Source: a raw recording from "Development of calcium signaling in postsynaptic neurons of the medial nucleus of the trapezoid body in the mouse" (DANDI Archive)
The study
The MNTB is an auditory brainstem relay of glycinergic neurons, each driven by a giant glutamatergic synapse, the calyx of Held. The authors image calcium in brainstem slices from mice aged one day to three weeks, spanning hearing onset at about day 12, while giving transmitter receptor agonists or trains of electrical stimuli, to ask how calcium signalling changes with age.

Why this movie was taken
It is one of many recordings, here 100 Hz electrical stimulation (0.7 mA in the acquisition name) of a slice from a female mouse at postnatal day 21. Widefield GCaMP fluorescence brightens as calcium rises. Left: fluorescence, fixed contrast, not corrected for bleaching. Right: dF/F against each pixel's running 40 s median after removal of a linear trend; black -1.5%, dark grey no change, white +4.6%. This view suppresses slow or sustained changes. Paired light and dark edges suggest movement; horizontal bands or uniform shifts may be optical. Every second raw frame is shown, 97 frames about 2 s apart over 192.6 s, excerpted from raw frames 31-223 of 240, pixels binned 4x4. Motion was not corrected. Stimulation times and spatial scale are not recorded. The recording was not selected for its content and may be uneventful.

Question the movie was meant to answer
Does calcium-indicator fluorescence change in MNTB cells during the recording with 100 Hz stimulation at this age and, if so, when and where?

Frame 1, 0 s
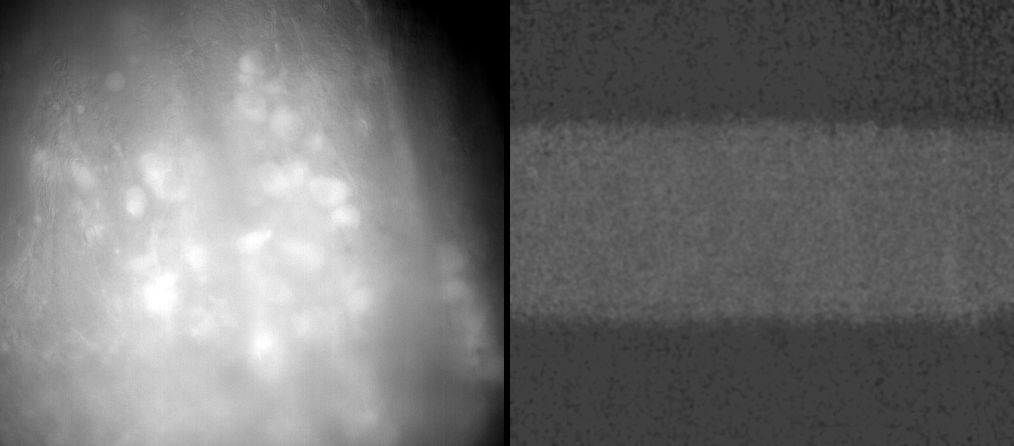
These are glycinergic principal neurons of the MNTB, which turn precisely timed input from the opposite ear into inhibition for other auditory brainstem nuclei. In work on this synapse, each round soma is driven by one calyx of Held, whose glutamate opens AMPA receptors and fires about one spike per presynaptic spike. Calcium can enter postsynaptically through voltage-gated channels, calcium-permeable AMPA receptors and NMDA receptors. By P21, well after hearing onset, NMDA current has usually fallen, spikes are brief and calcium handling is strong, so a 100 Hz train, modest for a mature calyx, may raise somatic calcium only slightly. The experiment asks whether GCaMP reports any rise, and in which cells.

Now the nucleus shows GCaMP-expressing, rounded somata in loose clusters, probably principal cells, within a glow from out-of-focus cells and neuropil. Their unequal brightness may reflect expression, depth or resting calcium, so it cannot by itself identify active or damaged cells. No soma stands out in dF/F; the straight-edged band crosses cells, neuropil and dim tissue alike, so it is most likely a lighting or camera effect rather than calcium. The neurons therefore show no cell-specific response yet, although a slow or sustained change would be hidden in this view.

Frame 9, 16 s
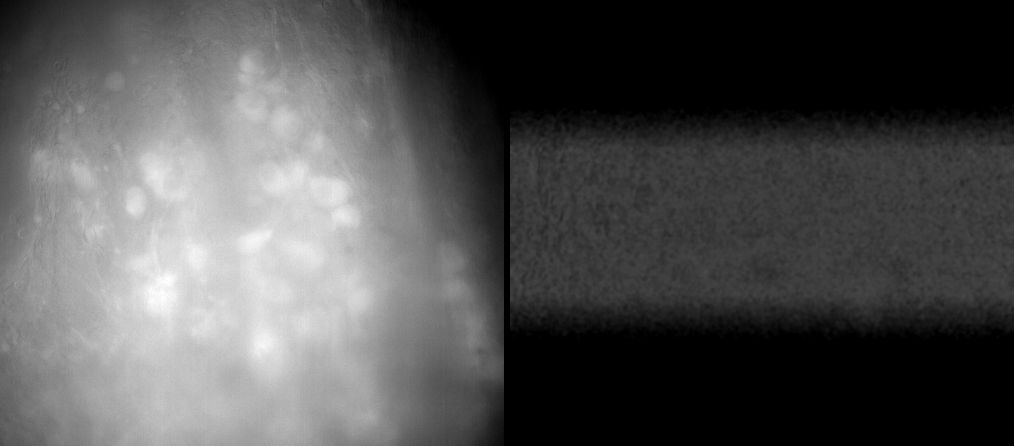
The principal neurons still show no calcium response that can be told apart from the background. Through the central band, where dF/F stays fairly steady, no soma brightens as a filled, cell-shaped spot, and the same cells keep their relative brightness in the fluorescence. Any train delivered in this interval therefore left no somatic GCaMP rise that these frames resolve. A small or brief transient, quickly buffered and extruded as expected at P21, could still be missed between samples. Cells in the outer zones cannot be judged, because the bands there swing from bright to dark across cells and dim tissue alike, which supports the earlier optical reading.

At about 10 s the somata and fibres briefly show paired light and dark edges, all offset in a similar direction, and these are gone by 14 s. The slice most likely shifted slightly and returned, perhaps from vibration or perfusion. Calcium entry should instead fill individual somata, and nothing here ties the shift to stimulation.

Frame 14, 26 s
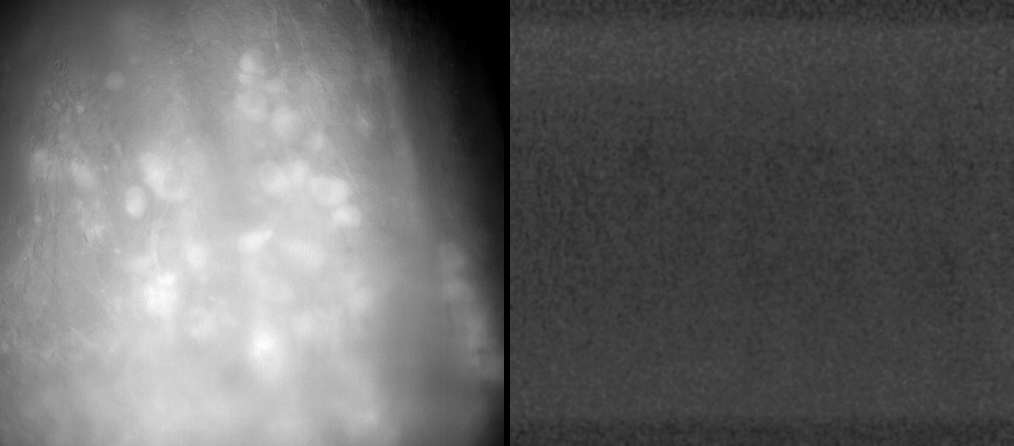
Nearly all the principal neurons still hold calcium steady at this sensitivity. From 20 s the banding weakens enough to judge the outer zones too, and no group of somata brightens together, as might be expected if a train had recruited many calyces and raised calcium detectably.

One blurred cell low on the dim-edge side of the main clusters instead begins to fade. Relative to its surroundings its fluorescence holds until about 18 s, then drops by roughly 0.5% by 26 s. The very faint, soma-sized light patch over it from 16 to about 22 s is therefore not a calcium rise: the running baseline takes in the seconds on both sides of a frame, so a cell about to dim looks bright against it. Falling resting calcium, loss of GCaMP from a damaged cell, or a slight local focus change could cause the fading, and nothing ties it to stimulation.

The band edges vanish across cells and dim tissue together between 18 and 20 s, too uniformly for calcium signalling.

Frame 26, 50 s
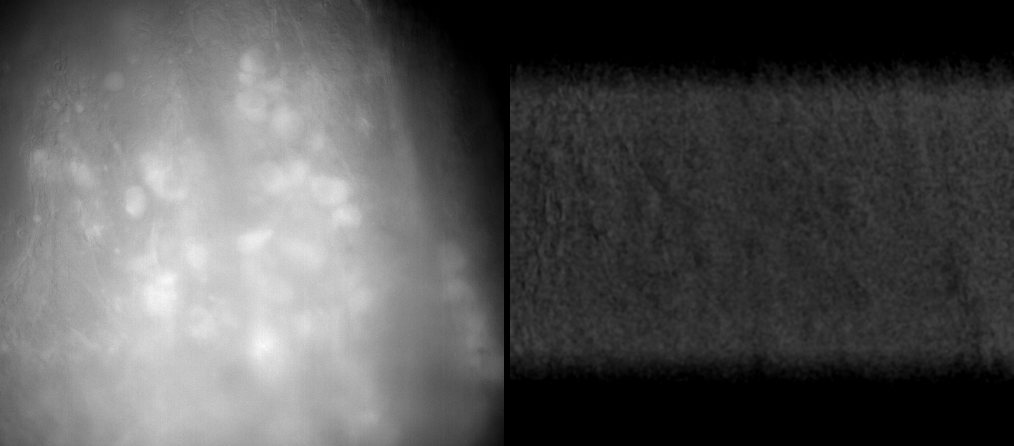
The principal neurons again show no calcium rise that can be told apart from the background. From 30 to 38 s, when the lighting is fairly even and most of the nucleus can be judged, no soma or cluster brightens as a filled spot, and the fluorescence keeps the same bright and dim cells. The blurred cell that began fading at about 18 s does not recover: its fluorescence levels off roughly 0.7-0.8% below its starting contrast with its surroundings, which is why its site looks marginally dim at 34 s. A lasting loss is not what a brief synaptic calcium load would leave.

At 42 and 50 s the outer zones drop sharply across cells, neuropil and dim tissue alike, so any somatic signal there is hard to read. From 46 s, fibres and cell borders show fine paired edges that persist at 50 s, suggesting a small slice shift or focus change. Dark streaks by the cells along the slice edge fit the same movement better than falling calcium.

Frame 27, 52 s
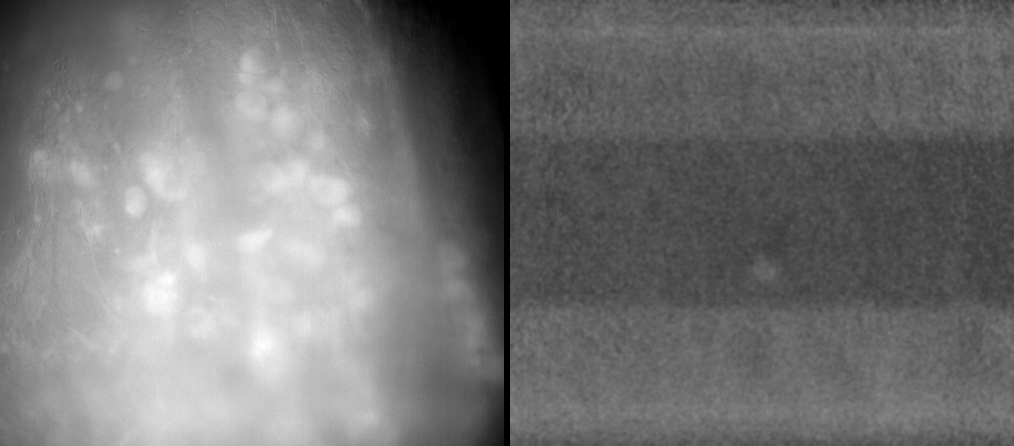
No principal neuron is brighter than it was a few seconds ago, although one cell stands out in dF/F. At 52 s a filled, soma-sized patch appears just below the bright elongated cell in the middle of the nucleus, about 0.5% above its surroundings. The fluorescence of that cell itself has not risen: its contrast with its surroundings stays within about 0.03% of the level it has held for the past 50 s. The patch therefore gives no evidence that its calyx was recruited or that calcium entered. The running baseline draws on the seconds before and after each frame, so a patch like this can mark a cell that has stayed level while its baseline falls, as happened at the other fading cell at 16-22 s.

A slice shift does not explain it, because the fine paired edges have largely faded and no other cell is displaced. The outer zones jump from dark to bright across all tissue, again optically.

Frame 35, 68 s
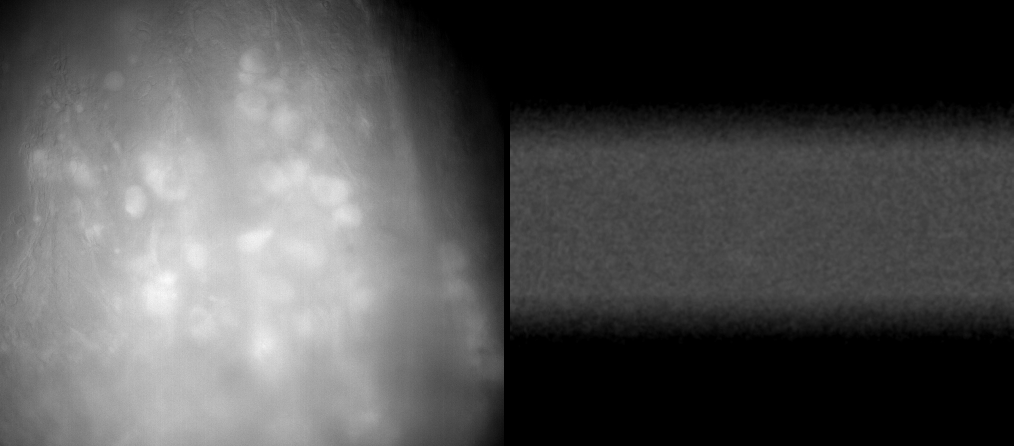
The cell below the bright elongated one starts to lose fluorescence. It holds level until about 55 s, then falls away from its surroundings smoothly, by about 0.3% at 60 s and 0.7% at 68 s, with a time constant near 20 s. The patch that is clearest in dF/F at 52-58 s and gone by about 66 s is this same fall seen against a baseline that already includes it; there is no calcium rise to explain.

The onset is abrupt, the fall is confined to one soma-sized area, and its neighbours neither dim nor move, so bleaching, movement or a focus change are poor explanations. Most of the local signal is glow from other depths, so the true loss within this cell must be larger than it looks. One possibility is that its membrane has failed and soluble GCaMP is leaking out; another is that calcium is falling from an abnormally high resting level. The movie cannot separate these.

No other soma brightens at 60-62 s, when nearly the whole nucleus can be judged, which argues against broad recruitment of calyces. By 68 s the outer zones darken across all tissue, an optical loss.

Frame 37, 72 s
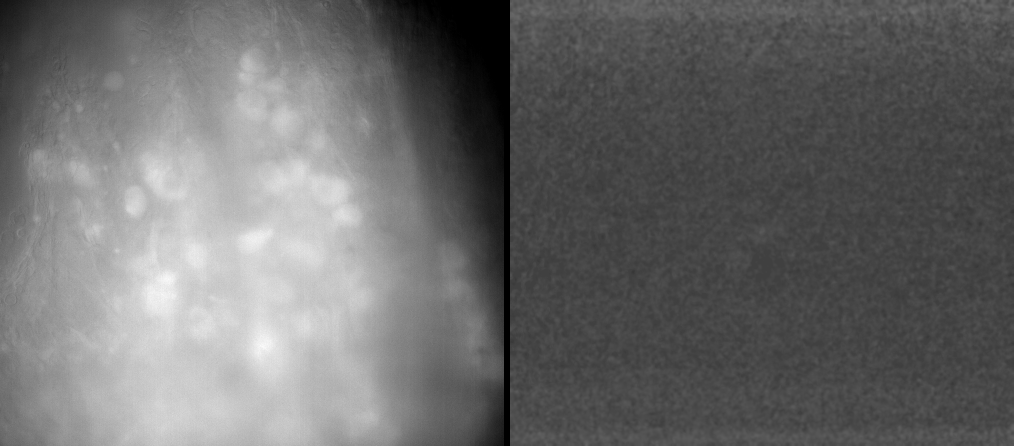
The cell below the bright elongated one keeps dimming, to about 0.9% below its earlier contrast with its surroundings by 72 s. The slight darkness of its area in dF/F at 70-72 s is therefore part of a continuing loss, not an undershoot after a transient. The slice moves very little between 52 and 72 s and no other cell shows paired edges, so a shift around the elongated cell does not account for it. The faint light patch over or beside that elongated cell is partly a matter of contrast with its fading neighbour.

A loss that goes on for many seconds without recovery is unlike a synaptic calcium load, which should rise first and then clear. The other principal neurons hold steady. By 72 s the outer zones have recovered across all tissue, so nearly the whole nucleus can be judged, and no group of somata is raised together. If a train was delivered in this interval, it left no widespread, lasting calcium load detectable here, though brief transients could be missed.

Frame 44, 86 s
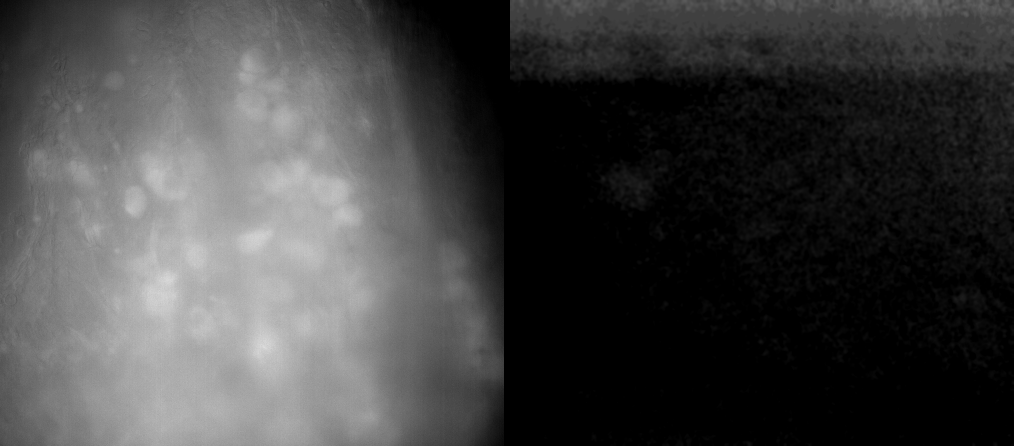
The principal neurons still show no coordinated calcium rise through 84 s. In the steadier central zone no soma brightens as a filled spot, although the outer zones again swing across cells and dim tissue alike. The cell below the bright elongated one has gone on fading, to about 1.2% below its former contrast at 84 s, without sign of recovery. That slow, one-way course fits lost indicator or falling resting calcium better than any evoked response.

Between 84 and 86 s fluorescence falls by about 4% over the nucleus, in somata, neuropil and the dim tissue at the edge by nearly the same proportion. Calcium clearance should not do this in every cell and the dim surround within 2 s, so reduced light or an optical disturbance is more likely. The timing may not be accidental: in a P7 slice from the same study, also driven at 100 Hz, a response begins at about 90-92 s, so a train could be due near here, but the times for this slice are unknown. One faint, soma-sized patch beside the bright oval cell dims less than its neighbours. It would have to stay on its cell to count as a calcium rise.

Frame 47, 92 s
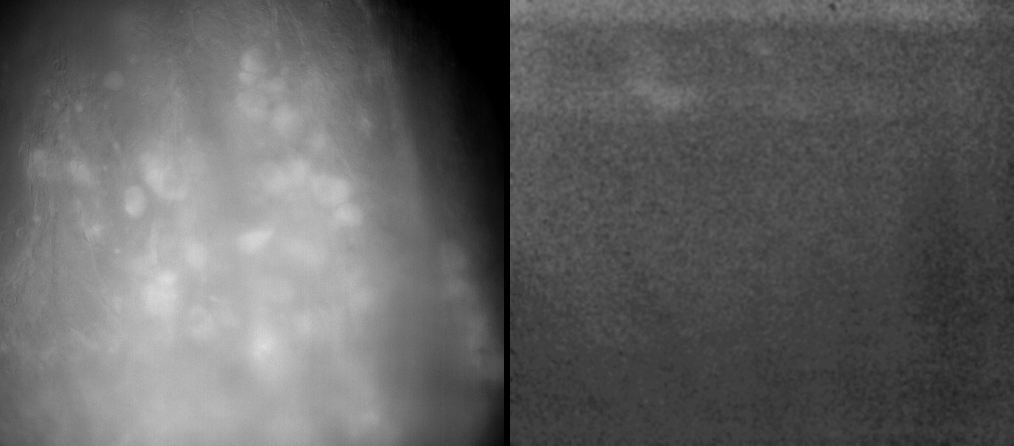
The principal neurons come through the dimming with no cell-specific calcium change, but the light does not come back. By 88 s fluorescence is about 5.6% down in the middle of the nucleus, and at 92 s it is still about 4% below its level before 84 s, in somata, neuropil and dim tissue alike. The near-normal dF/F at 92 s mostly reflects the running baseline stepping down to the new level. Neurons with different inputs and calcium handling would not fall by so nearly the same proportion, so this supports an optical cause, although a stimulus-linked change in tissue or focus cannot be excluded. At 92 s no soma stands out. In the P7 slice stimulated at 100 Hz, a few somata brighten by 2-5% over their surroundings from about this time; here no sampled soma exceeds its surroundings by more than about 0.2%.

The faint patch that might have been a local calcium rise at 86 s is probably not one: by 88 s a similar patch lies several soma widths away, and by 92 s one lies farther on, over tissue with no distinct soma. Somatic calcium would stay within its cell. An out-of-focus object drifting through the bath fits better.

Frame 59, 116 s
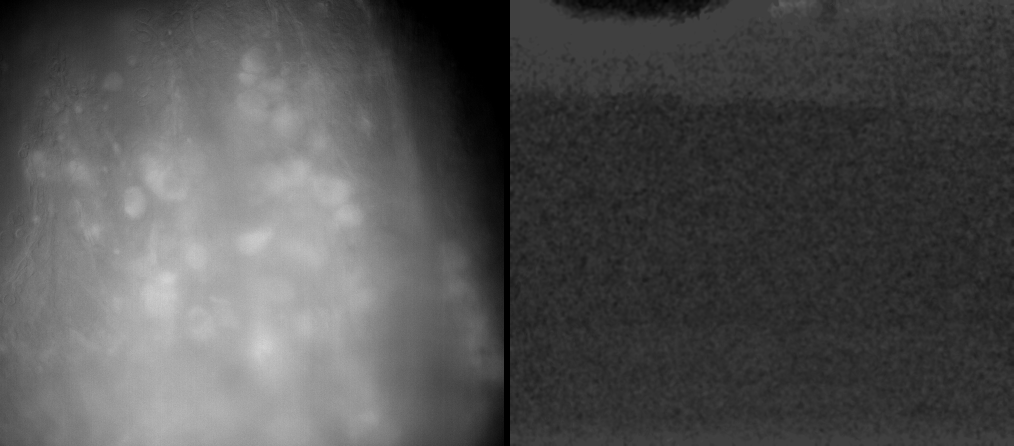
The principal neurons still show no cell-specific calcium rise. From 100 to 108 s, when most of the nucleus is readable at once, no soma lights up as a filled spot, and the cell below the elongated one settles at about 1.5% below its former contrast. Fluorescence stays some 5-6% under its level before the 84-88 s dimming and sinks slightly further, in somata, neuropil and dim tissue alike, which is probably light or baseline rather than calcium leaving every cell together. A train delivered here recruited no detectable lasting load, though brief, well-buffered transients could be missed.

One outlying round body, at the margin of the labelled tissue, starts to change: from about 104 s a small bright spot grows at its edge. This could be material condensing in a dying cell or bleb, or a small structure coming into focus.

At 96 s fine paired edges along fibres and cells suggest a small shift, with both outer zones off scale; the outer zones are lost again by 112 s. A dark, roughly soma-sized patch stays near the site of the 92 s bright patch from 100 to 108 s and is not seen at 112 or 116 s. No distinct soma lies there, so an object settled in the light path or a local optical change is likelier than falling calcium.

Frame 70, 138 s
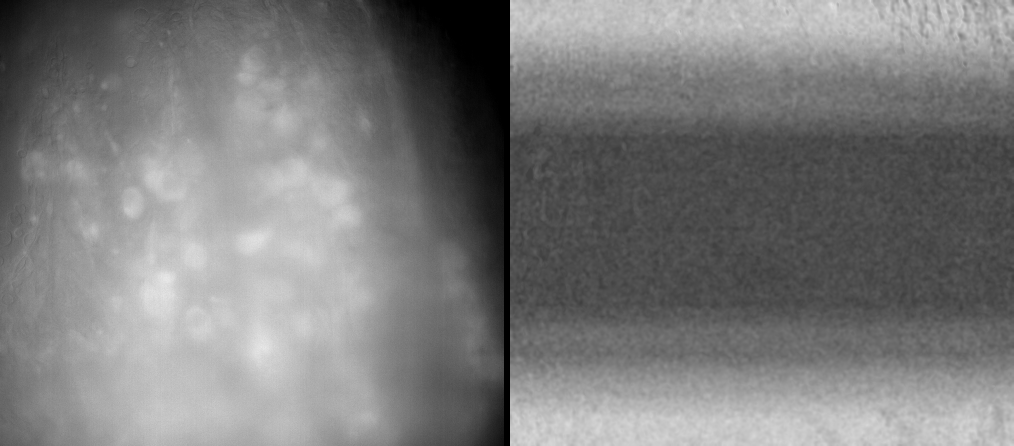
Fluorescence across the whole slice climbs back by about 4% between 116 and 138 s, in somata, neuropil and dim edge tissue by nearly the same amount, so no neuron shows a cell-specific calcium rise. In the same period the slice slides sideways and stays displaced, mostly between 124 and 134 s. A shared rise with a shared shift fits a change in light, bath or focus better than synaptic calcium. The dF/F view hides it: when all the tissue brightens steadily, each frame becomes its own running median, which is why the central zone looks blank, without even pixel noise, from 126 to 134 s. Those frames are therefore no evidence of stable calcium. The outer zones swing from bright to dark and back within seconds across cells and dim tissue, again optically.

The outlying round body begins to vanish. From about 120 s its even glow fades while the small spot at its margin grows brighter than the body itself. The light patch over it at 134 s marks this fading against its baseline, not calcium entry. A dying cell or membrane bleb losing soluble GCaMP, with a dense remnant left behind, would look like this. Some focus change also occurs here, since a neighbouring round body gains a sharper rim.

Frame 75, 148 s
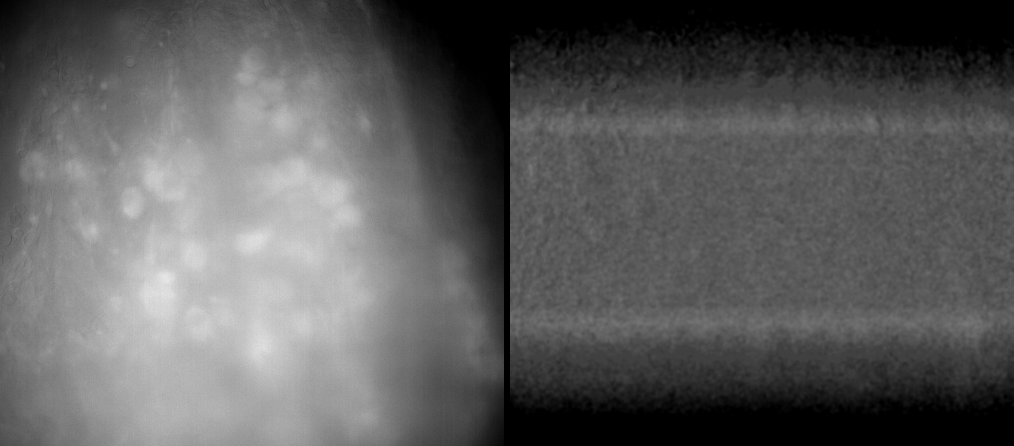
The principal neurons still show no coordinated or clearly cell-specific calcium rise. Pixel noise is back in the central zone, so its lack of filled bright somata is better evidence than at 126-134 s. The cell below the elongated one stays at its lowered level. A train delivered here raised no detectable, lasting load, though a small, rapidly cleared P21 transient could pass between samples.

The blurred, bright cell low in the nucleus looks very faintly light around 140-144 s, but its fluorescence does not rise; it slips a few tenths of a percent against its surroundings. Fine paired edges along cells and fibres at 142-146 s point to a slight slice shift or focus change, which would also alter a bright soma. A tiny dark spot beside a cell at the slice margin persists from 140 to 146 s and is smaller than a soma, so movement is likelier there than calcium loss.

The fading round body is different: it keeps losing its even glow in place, and by 148 s about half of its contrast is gone, with the compact bright spot at its margin near its brightest. By 148 s both outer zones plunge within 2 s across all tissue, again optically.

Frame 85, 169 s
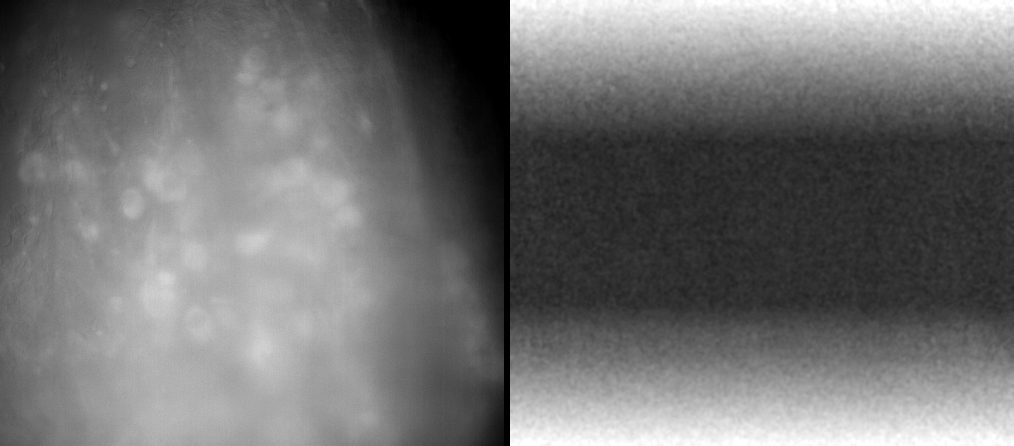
The principal neurons still show no cell-specific calcium rise. At 152-154 s, when pixel noise is present and most of the nucleus is readable, no soma brightens as a filled spot. The cell below the elongated one stays at its lowered level, while the blurred low cell goes on slipping slightly against its surroundings, as several bright somata do, probably mainly from bleaching. Any train here left no somatic load these frames resolve, though brief P21 transients remain possible.

The outlying round body has lost most of its contrast by 169 s, with the compact spot still bright at its margin, a course that suits a dying cell or bleb emptying its indicator.

Fluorescence in the whole nucleus falls by a further 2-2.5% between 150 and 169 s, in cells and dim tissue alike. When all pixels drift together, one frame can supply the running median for nearly all of them, so the central zone sits almost exactly at zero without noise at 158 s, and much of it nearly does at 165 s. These moments say little about whether calcium was stable. The outer zones fall off scale at 158 s and exceed it at 169 s, again optically. Fine streaks along slice-edge fibres at 163 s suggest a slight shift.

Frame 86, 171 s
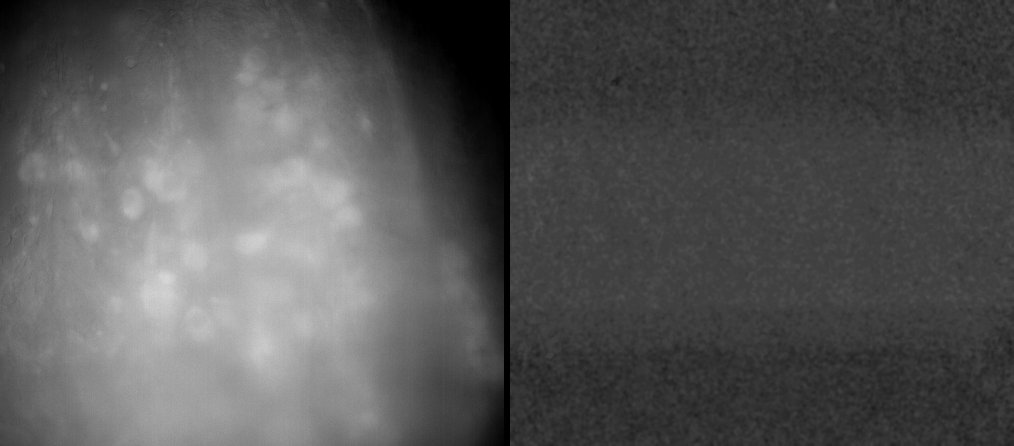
The principal neurons still show no cell-specific calcium rise, and at 171 s nearly the whole nucleus can be read. No soma or cluster stands out as a filled spot, and the fluorescence keeps the same bright and dim cells, apart from the one below the elongated cell, which remains faded. A train just before this frame left no widespread somatic load above the noise, although a small P21 transient could already have been cleared. The evidence is weaker in the central zone, where many pixels again sit near zero with only faint light speckle, probably because this frame lies close to their running median.

Within 2 s the outer zones fall from above scale to slightly below baseline while the central zone rises slightly, with no difference between cells and dim tissue. Opposite changes divided by straight boundaries again fit lighting, not synaptic recruitment.

The outlying round body has now almost disappeared, leaving only its compact bright spot. The tiny dark mark in dF/F lies at that spot, and slight movement or a small dimming of so sharp an object would produce it.

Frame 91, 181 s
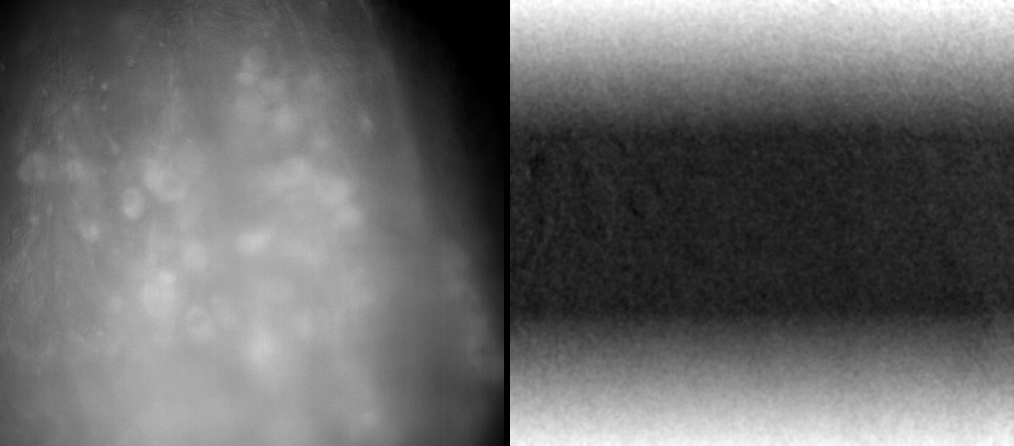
The principal neurons hold steady through one of the recording's longest readable stretches, with no calcium rise that can be told apart from the noise. From 171 to 179 s nearly the whole nucleus stays close to baseline, and no soma or cluster fills in. The evidence is best at 173 and 175 s, when pixel noise is present across the central zone, and weaker at 177 s, when many pixels there again sit near zero. The cell below the elongated one stays level at its faded brightness, so whatever it lost has not been restored, and no further cell fades abruptly here. A small spike-driven rise, cleared within a second or so at P21, could still be missed.

At 181 s the outer zones exceed the scale while the central zone drops by roughly 1% across somata and neuropil alike, again optically. A thin dark crescent edges the bright oval cell, with fine streaks along nearby fibres. Falling calcium should darken the whole soma, so a slight shift or focus change is likelier.

